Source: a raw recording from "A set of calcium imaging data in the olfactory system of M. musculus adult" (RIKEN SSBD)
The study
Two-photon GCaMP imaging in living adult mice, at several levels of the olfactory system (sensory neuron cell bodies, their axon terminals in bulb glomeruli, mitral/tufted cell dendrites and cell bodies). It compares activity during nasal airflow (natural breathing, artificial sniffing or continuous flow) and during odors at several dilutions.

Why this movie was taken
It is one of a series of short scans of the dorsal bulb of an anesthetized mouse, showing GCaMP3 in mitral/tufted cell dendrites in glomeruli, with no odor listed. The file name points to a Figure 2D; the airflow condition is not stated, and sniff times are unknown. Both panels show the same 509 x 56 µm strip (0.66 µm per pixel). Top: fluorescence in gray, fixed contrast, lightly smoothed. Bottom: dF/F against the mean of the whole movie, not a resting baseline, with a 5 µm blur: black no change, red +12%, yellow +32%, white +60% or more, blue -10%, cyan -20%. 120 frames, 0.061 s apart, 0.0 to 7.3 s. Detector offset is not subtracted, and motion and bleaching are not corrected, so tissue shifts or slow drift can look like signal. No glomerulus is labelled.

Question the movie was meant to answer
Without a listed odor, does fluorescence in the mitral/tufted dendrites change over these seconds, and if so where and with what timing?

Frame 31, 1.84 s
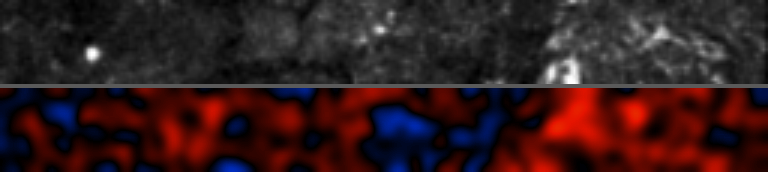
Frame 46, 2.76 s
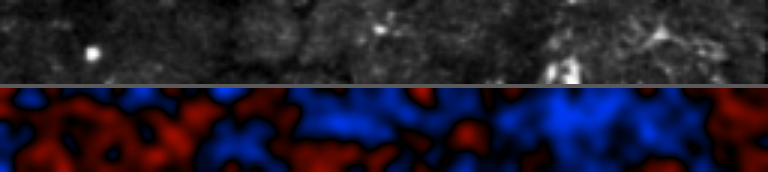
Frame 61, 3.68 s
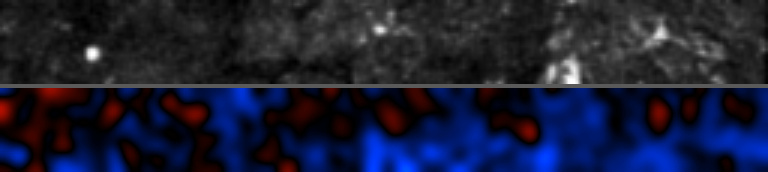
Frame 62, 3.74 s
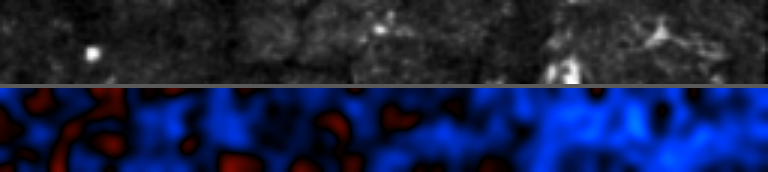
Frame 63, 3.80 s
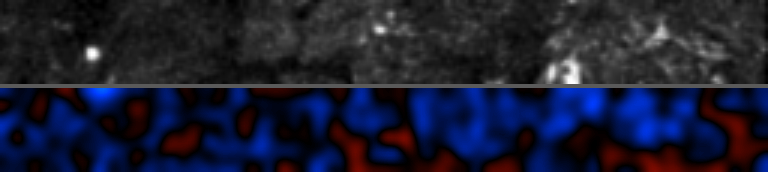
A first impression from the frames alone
The rhythm may sweep across the bulb surface in order, like a phase gradient or travelling wave. Seen in frames: the far end recovers early (2.76, 3.80, 4.85 and 6.93 s) and also fades early (1.23, 4.66 and 4.97 s), as a true phase lead should. The notes measured mid-strip lags of about 35 ms near the compact structure and 80 ms beyond it. Together these suggest an ordered delay across several territories; if continuous, I roughly estimate a few millimetres per second. Line timing cannot explain a delay lying along the scan lines. Inference: glomeruli with different sniff phases, a spreading circuit wave, or a mechanical pulse crossing the tissue. Distinct steps at glomerular borders would favour input timing; a smooth ramp crossing borders would favour a wave or motion.

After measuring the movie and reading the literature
Neighbouring smell-bulb patches keep different breathing-rhythm delays
In an anesthetized mouse with no odor listed, parts of one strip of smell bulb flicker about 2.9 times a second (a breathing-like rate) at steady delays that run in order and rather smoothly along this strip, but in 2 of 2 other testable recordings the delays go back and forth, as separate patches with their own timing would.

Two tests this question needs cannot be run: no glomerular borders are available to ask whether phase jumps at them, and no structural marker to exclude focus motion. One test I ran goes against my reading: within the main movie a smooth, one-directional curve describes the delays better than steps (BIC 33 against 58).

What is seen is solid. Mitral and tufted dendrites brighten and dim at 2.9 Hz, a plausible breathing rate, although no breathing trace exists. The far end leads the bright territory by 20 ms in 17 of 17 cycles. Mid-strip neuropil lags by 26 ms (15 of 17), 34 ms (17 of 17) and 61 ms (17 of 17). The scan's own row delay was recovered as about 43 ms in one territory and removed, so the method can see such delays. The order is fully consistent with a single direction. The first reader's observation therefore stands. The mid-strip lags shrank between halves (73 to 51 ms, and 37 to 14 ms), so they are not perfectly fixed.

The wave reading is weaker. In 2 of 2 other testable movies a single direction is rejected both ways. In movie 30 one patch leads both neighbours by 54 to 60 ms in 17 of 17 cycles; in movie 82 a patch leads both sides in 16 and 17 of 17. There, steps describe the delays better than smooth curves, clearly in 30 and modestly in 82. Movie 75 is too weakly rhythmic to test. In the main movie itself phase is nearly flat across the 100 um bright territory, and mid-strip strength varies partly apart from it, which suggests several sources.

I conclude that neighbouring territories, probably glomeruli, each hold their own phase in the breathing cycle, and that this strip happens to present them in order. Blur and out-of-focus light could turn steps into the smooth curve seen, as could a real local gradient; one-frequency data cannot tell these apart. Lateral motion at this rate is at most 0.08 um in the main movie. Whether the phases arise in the nose or in the circuit is untested, and the strips' relative positions are unknown, so larger-scale order is not excluded.

Diverse sniff phases among glomeruli are known. The nearest paper opened is PMC7378796. The probable source, Iwata et al. 2017, could not be opened and is cited for glomerulus-specific sniff oscillation. PMC6768483 reports that large-scale dorsal order emerged with odor and not in clean-air breathing. What is left is a position-resolved lag profile from a single strip.

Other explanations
Local spreading wave or true phase gradient. For: in the main movie the order is monotonic and a smooth curve beats steps. Against: nearly flat phase over 376-472 um; order absent in 2 of 2 testable other movies. About 10%. Orientation and position of the strips are unknown, so a larger-scale gradient is not excluded.
Tissue motion or a mechanical pulse. For: a rhythmic shift exists, up to 0.08 um in x in the main movie (peak/background 27; injected 0.3 um recovered as 0.33). Against: about 1/25 of a native pixel, and the modulation fills neuropil patches and stops at their edges. Focus (z) motion untestable without a structural marker. About 10%.
Mixing of early and late light without any separate mid-strip source. For: non-negative mixtures of three phases fit every column (residual up to 0.006), but this is nearly guaranteed at one frequency. Against: weak strength correlation of 256-345 um with the main territory. About 8% alone; likely a contributor to the best explanation.
Scan timing: rejected, delay lies along rows and was removed.
Noise: rejected beyond 210 um (coherence 0.86-1.00; off-band median 0.28, max 0.65).

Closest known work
Nearest opened: PMC7378796 (passages): sniff-locked glomeruli of sensory axons (100% locked under anesthesia after warping) with a histogram of preferred phases, plus mitral/tufted cells. Same: respiration-locked signals and phase measured per glomerulus. Differs: no position-resolved phase map in the passages read. Left as new here: only the column-by-column lag profile of mitral/tufted dendrites, which is a small addition.
Iwata et al. 2017 (no PMC id, not opened; known through PMC12506969): glomerulus-specific oscillation without odor, probably the same data.
PMC12506969 (opened, passages): source of that summary; interneuron and behaviour study.
PMC6768483 (opened, passages): calls a posterior-lateral to anterior-medial dorsal 'wave' well established (citing Spors 2006), but reports that its ordering emerged with odor and not in pre-odor breathing. Differs: sensory axons, whole-bulb scale.
PMC8059884 (opened, passages): diverse inhalation-linked glutamate timing across glomeruli; odor-driven.
PMC6597857 (opened, passages): clean-air responses rare in superficial tufted cells (22/231), absent in mitral cells (0/89); slow artificial inhalation. This runs against expecting strong no-odor rhythm, under different conditions.
PMC3610170, PMC13116878 (opened, passages): sniff-locked odor responses; stable basal glomerular map. No phase order in the passages read.

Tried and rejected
Processing of the raw data: the lags are not made by column averaging, colour decoding or F0 division (the gray panel agrees) or by scan timing (row-corrected). The 5 um blur and averaging over 56 um of depth-blurred, slanted borders can turn steps into ramps, so the smoothness of the curve could be produced by processing and optics.
Steps versus one straight ramp: an unfair comparison, superseded by a check, where a smooth curve wins in the main movie; steps win in movies 82 and 30.
Background subtraction: leaves and steepens the latest patch (72-107 ms) and leaves 6-45 ms nearer the main territory; depends on the background chosen.
Regressing main and far out of mid-strip leaves 11-14% of variance; this goes nominally against a separate mid-strip source, but two complex regressors at one frequency absorb any lag, so it is not decisive.
Motion: first script failed, rerun with injected control; the dim left of movie 82 could not be registered reliably.
Not possible here: border overlay, rotated scan, breathing trace, structural marker.
Left 200 um of the main strip: too weak to interpret.

